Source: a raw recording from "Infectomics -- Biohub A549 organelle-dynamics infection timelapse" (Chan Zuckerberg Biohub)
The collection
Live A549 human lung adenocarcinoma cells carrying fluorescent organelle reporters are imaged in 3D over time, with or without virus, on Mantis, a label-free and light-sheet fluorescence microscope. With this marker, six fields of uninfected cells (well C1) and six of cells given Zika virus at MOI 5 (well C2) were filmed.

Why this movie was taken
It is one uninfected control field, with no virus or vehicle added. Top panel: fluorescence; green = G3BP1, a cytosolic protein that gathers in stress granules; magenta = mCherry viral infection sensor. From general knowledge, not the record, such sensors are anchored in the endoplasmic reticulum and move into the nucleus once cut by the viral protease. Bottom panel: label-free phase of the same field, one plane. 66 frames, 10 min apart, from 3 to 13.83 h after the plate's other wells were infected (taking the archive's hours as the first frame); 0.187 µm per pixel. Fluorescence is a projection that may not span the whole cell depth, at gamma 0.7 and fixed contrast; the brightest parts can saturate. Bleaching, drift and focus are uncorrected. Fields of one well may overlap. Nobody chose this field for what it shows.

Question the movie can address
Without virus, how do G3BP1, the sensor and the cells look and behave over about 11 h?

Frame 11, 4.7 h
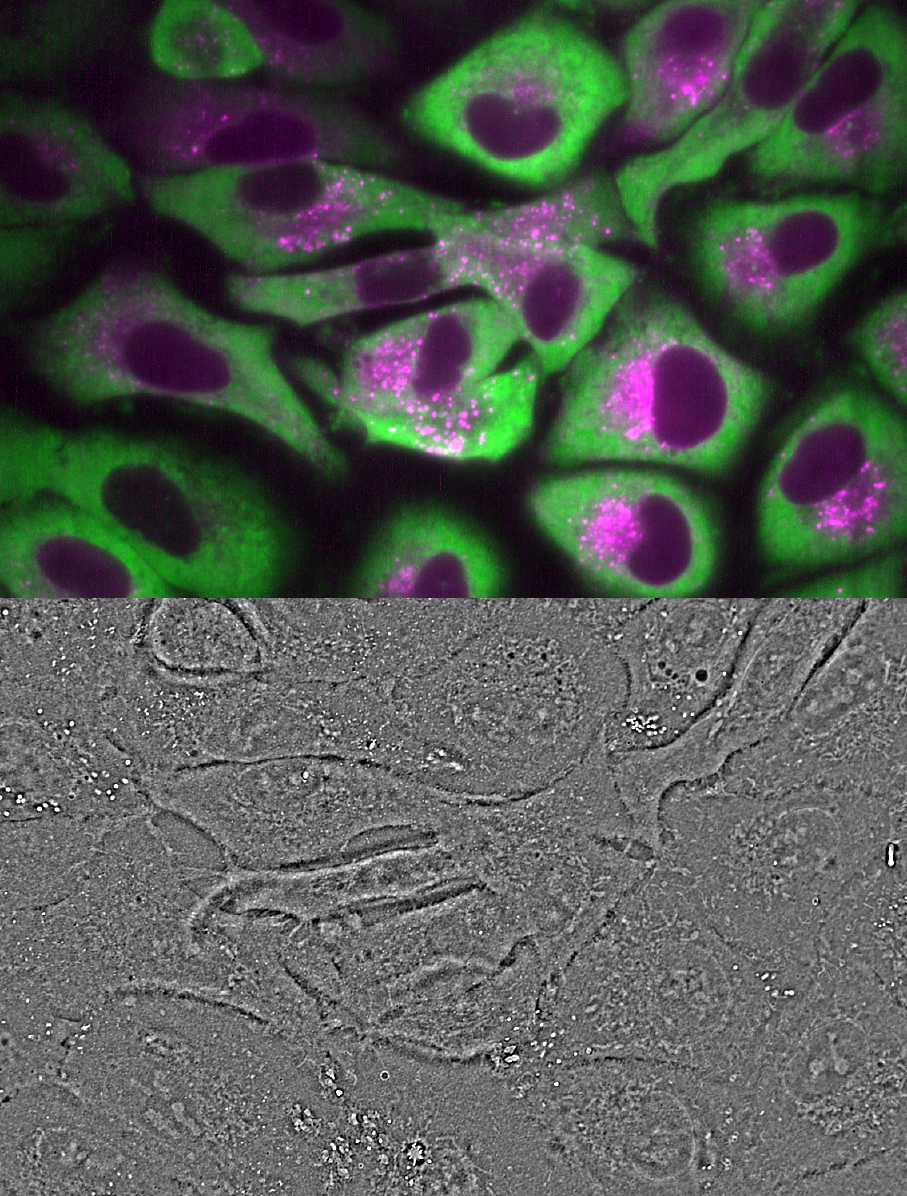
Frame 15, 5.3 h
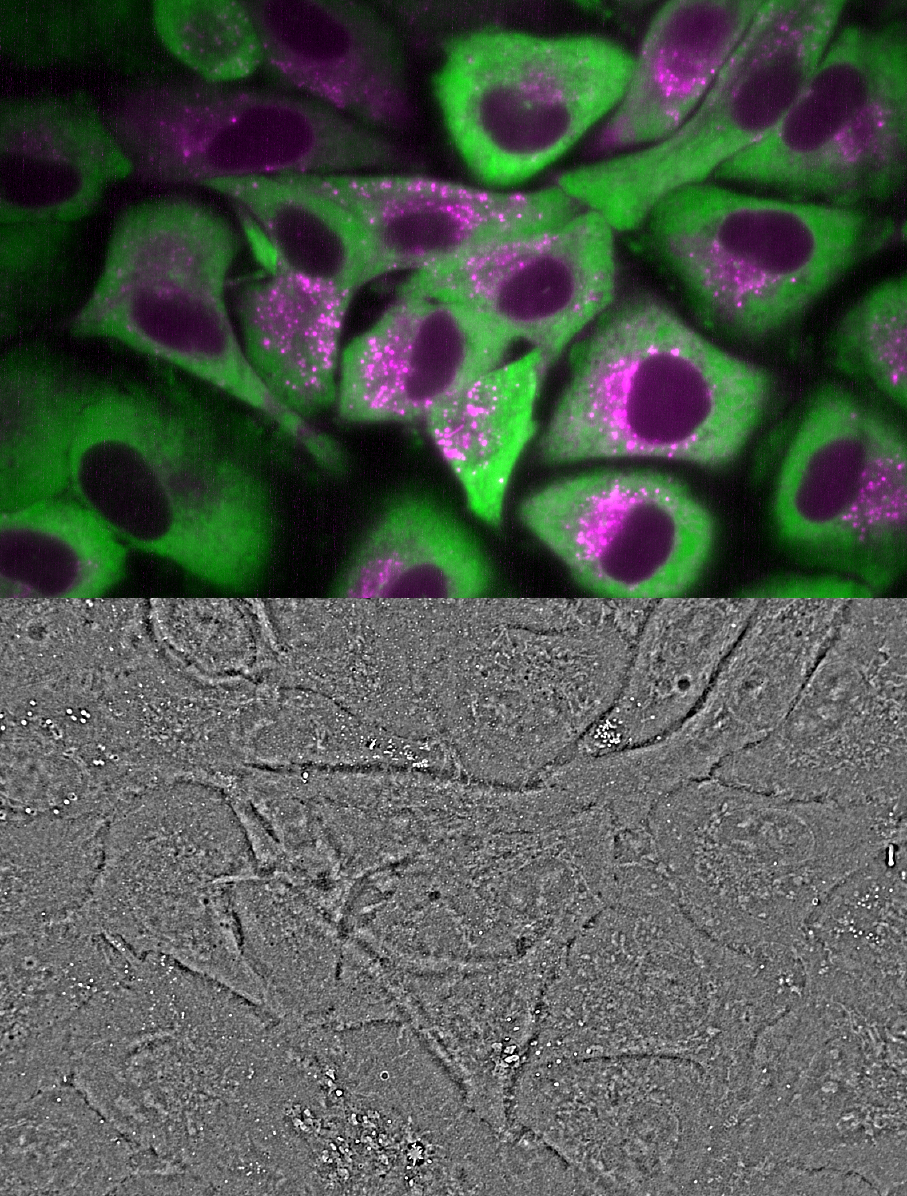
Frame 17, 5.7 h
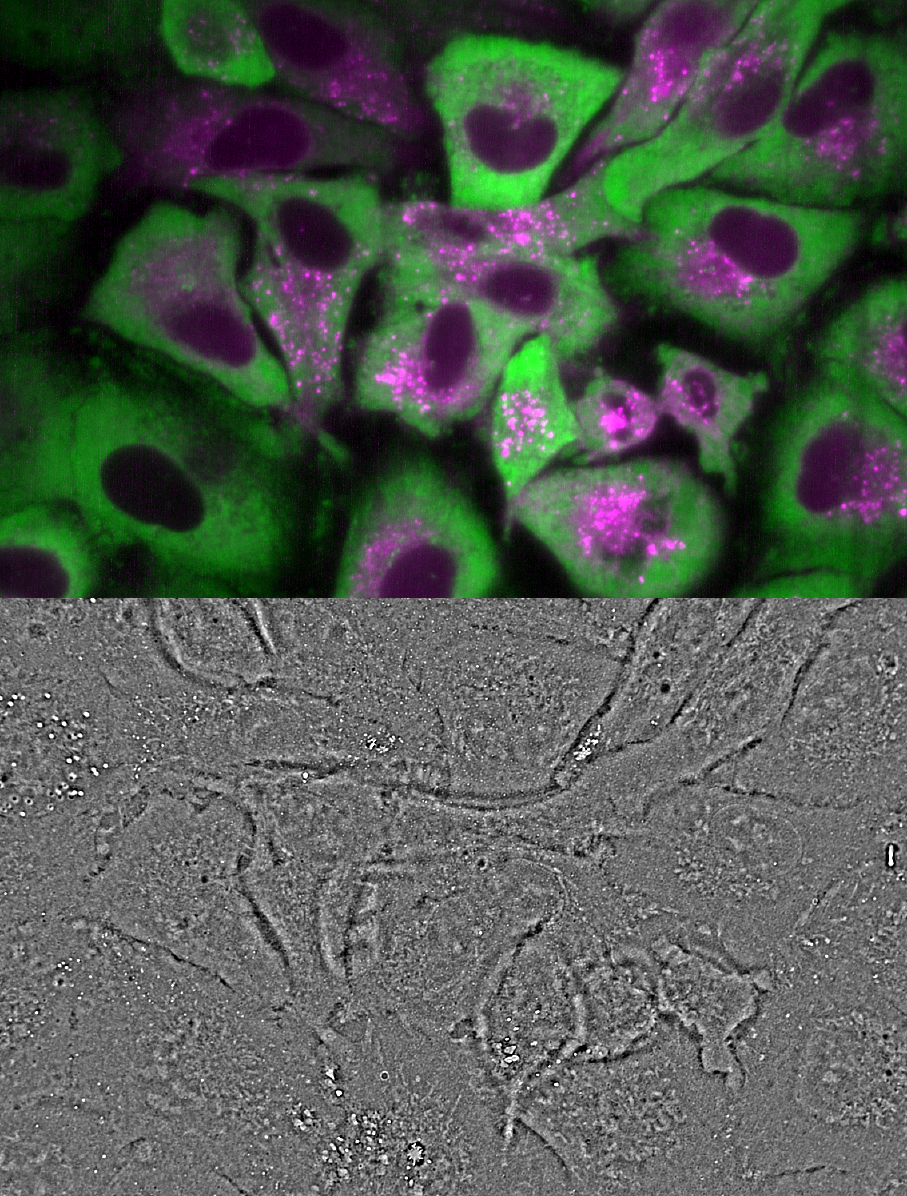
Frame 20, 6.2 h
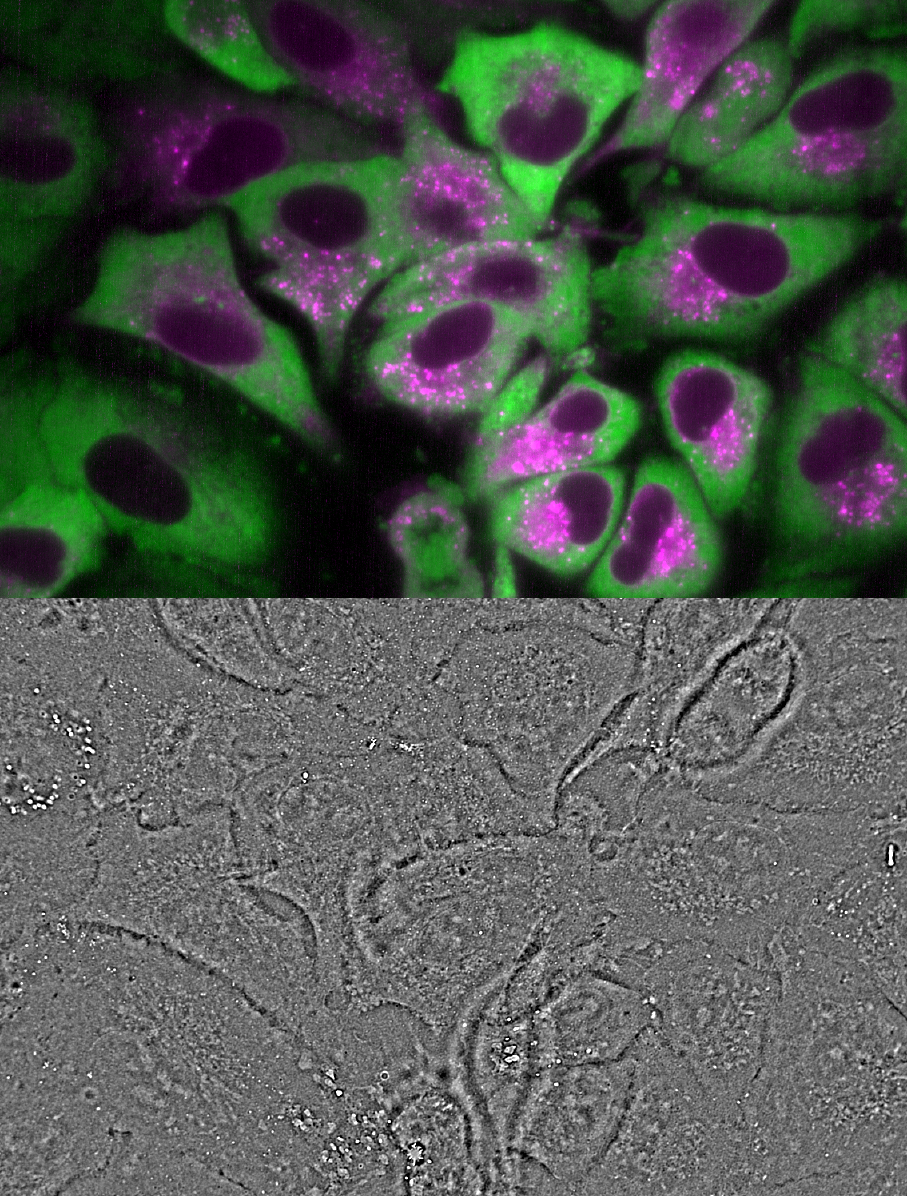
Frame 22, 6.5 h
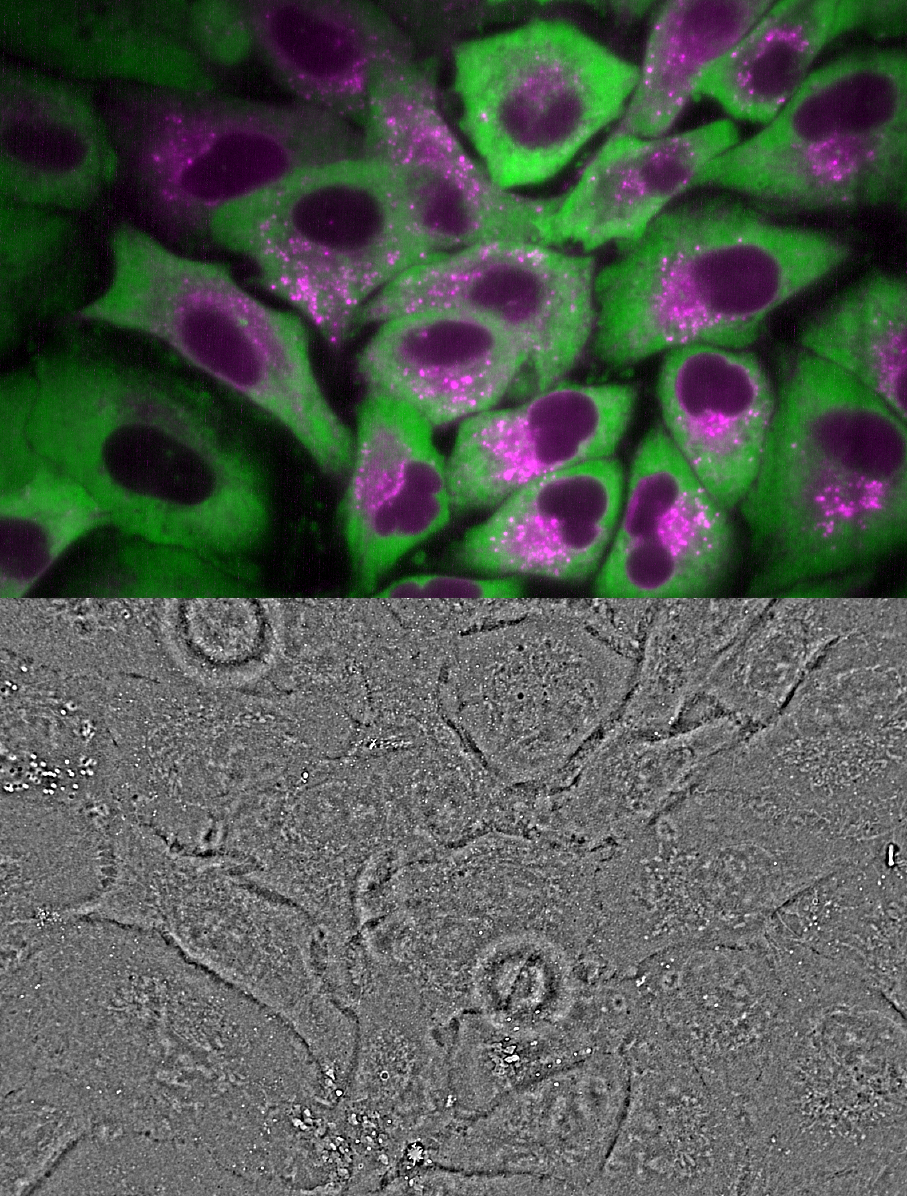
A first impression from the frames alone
Small, very G3BP1-bright bodies round up, lift, re-adhere and stretch, with a pale oval smaller than neighbouring nuclei. Seen: these bodies are brighter in G3BP1 and smaller than most neighbours. They switch between wedge, phase-ringed ball and spindle without visible division. The compact body carries an oval 6 to 9 µm across that excludes G3BP1 and has weak sensor signal (12.5 to 13.8 h), and the long wedge carries a similar oval. Earlier, the first wedge showed no nucleus even when exposed. Inference: they could be small nucleated cells with weak adhesion, cytoplasts or mini-cells left by unequal division, or fragments with a vacuole. If any is enucleate, it stays motile for hours in an uninfected culture, which would be unusual.

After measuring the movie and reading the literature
Bright "mini-bodies" are probably small nucleated cells
Of three small bright bodies that change shape in an uninfected lung-cancer cell culture, one clearly gains a visible nucleus-like oval as it is watched and two are probably ordinary small cells as well, so no nucleus-free moving fragment is shown.

The first reader saw small, very green bodies that change between wedge, ball and spindle, and asked whether some lack a nucleus. The deciding test, a DNA stain or the full stack, was not available. In this projection no nucleus is resolved in the wedge (0 of 8 frames) or in the ball (0 of 6), although the bright cell that precedes the wedge shows an oval in 4 of 4 frames. That part of the first reader's observation stands.

The shape changes and brightness are also real. Bright lobes carry 2.5 to 4 times the field's median G3BP1 in 10 of 11 sampled frames, with almost no clipping, and phase rings mark the rounded stages.

The compact body shows why an absent oval means little here. It has none in frames 50-55, a faint one at 56-57 and a sharp one in 9 of 9 frames from 58 to 66. Before the oval appears, its interior G3BP1 level (0.39-0.47 of the bright level) is like that of the wedge (0.29-0.55); afterwards it is 0.13-0.22. The projection may not span the whole depth of a raised cell, so a nucleus above the captured slices is the likely reason. This is inferred.

The oval behaves like a nucleus. It loses G3BP1 and keeps the sensor at cytoplasmic level (0.91-1.20 in 9 of 9 frames). Four vacuoles elsewhere lost sensor (0.62-0.83), but 4 of 14 neighbouring nuclei fall in that same range, so the test is only supportive. It is small, 55 um2 against a median of 119, below 14 of 14 neighbours. A proven daughter cell in another control field, also rounded and ringed, has a nucleus of 55-69 um2. Nuclear outline is known to follow cell spreading (PMC4177564).

The links between wedge, ball and spindle are inferred, since the wedge leaves the fluorescence plane at frames 20-26 and two rings appear. A division above the layer, as known in confined epithelial cells (PMC4696517), is neither supported nor excluded by ring size. The compact body is a different cell.

There is no source paper. I commit to a nucleated cell for the compact body (about 95%) and, less firmly, for the wedge and spindle (about 80%). A motile anucleate fragment remains at about 6%, and nothing here is shown to be new.

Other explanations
1. Anucleate motile fragment: wedge about 8%, ball/spindle about 5%, compact body under 1%. For: no oval in 8 of 8 wedge and 6 of 6 ball frames while the preceding cell had one. Against: the compact body looked the same for 6 frames and then showed an oval; an oval of sorts is seen in the spindle.
2. Fragment with a fluid vacuole: compact body about 3%. For: small, G3BP1-poor. Against: sensor retained, single stable oval. The sensor test overlaps (4 of 14 nuclei in the vacuole range), and a large vacuole in the Zika field was uninformative.
3. Unequal division or mini-cell with a nucleus: about 6%. For: compact oval below 14 of 14 neighbours. Against: no such division seen; one proven daughter has the same size.
4. Wedge divided above the layer at frames 21-25: about 15-20%, compatible with the main explanation. For: one ring becomes two, and a dark bar crosses ring 1 at frames 22-24. Against: ring 1 does not shrink (10.8 to 10.5 um), though ring size depends on focus.
5. Lobes of neighbouring cells: wedge about 6%, others about 1%. The bright piece at frames 7-10 is probably the leading lobe of a stretched cell. Against: ball and compact body have their own outlines.

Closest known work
Nearest opened: PMC4696517: confined mitotic MDCK cells rise out of confinement and both daughters return. Same: rounding, lifting and resettling. Differs: micropillars, proven mitosis; here division of the wedge is unproven. Nothing is left as new beyond an example with a G3BP1 reporter.
PMC4177564 (opened): nuclear projected area follows cell spread area; the nucleus rounds within minutes of trypsin detachment. Same: poorly spread cell, small nuclear outline. Differs: mesenchymal stem cells, Hoechst stain.
PMC7500557 (opened): artificially enucleated REF52 and HT1080 cells; cites work that polarity and 1D/2D migration persist without a nucleus. Relevant only if a body were anucleate.
PMC2001911 (abstract only): loosely attached melanoma variants are more motile. Different cells.
PMC13419584 (abstract only): motile neutrophil cytoplasts in lung capillaries. Different cell and process.
PMC3382600 (abstract only): confinement increases asymmetric division. Relevant to the mini-cell rival only.

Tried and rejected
- 'The preceding cell's oval nearly vanishes at frames 4-5': rejected by measurement; it stays at 0.10-0.24 in 4 of 4 frames (also 0.08-0.27).
- One lineage for all bodies: rejected.
- Interior dip within an automatic mask: wedge 0.34-0.57 and ball/spindle 0.39-0.54, but many masks spread into neighbours and two seeds failed, so the fixed-radius version is used; seeds there were placed by hand.
- Phase-ring diameter as a test of division: inconclusive. The band depends on focus; the fit failed at frame 58 (7.9 um), and the frame 18 reading is a different cell.
- Large vacuole in the Zika field as a negative control: uninformative, no sensor in its surroundings.
- Nuclear size tool: one neighbour seed failed; frames 7 and 56-58 are partial ovals and not used for size.
- Saturation as the cause of brightness: rejected.
- No automatic count of such bodies per field was made.

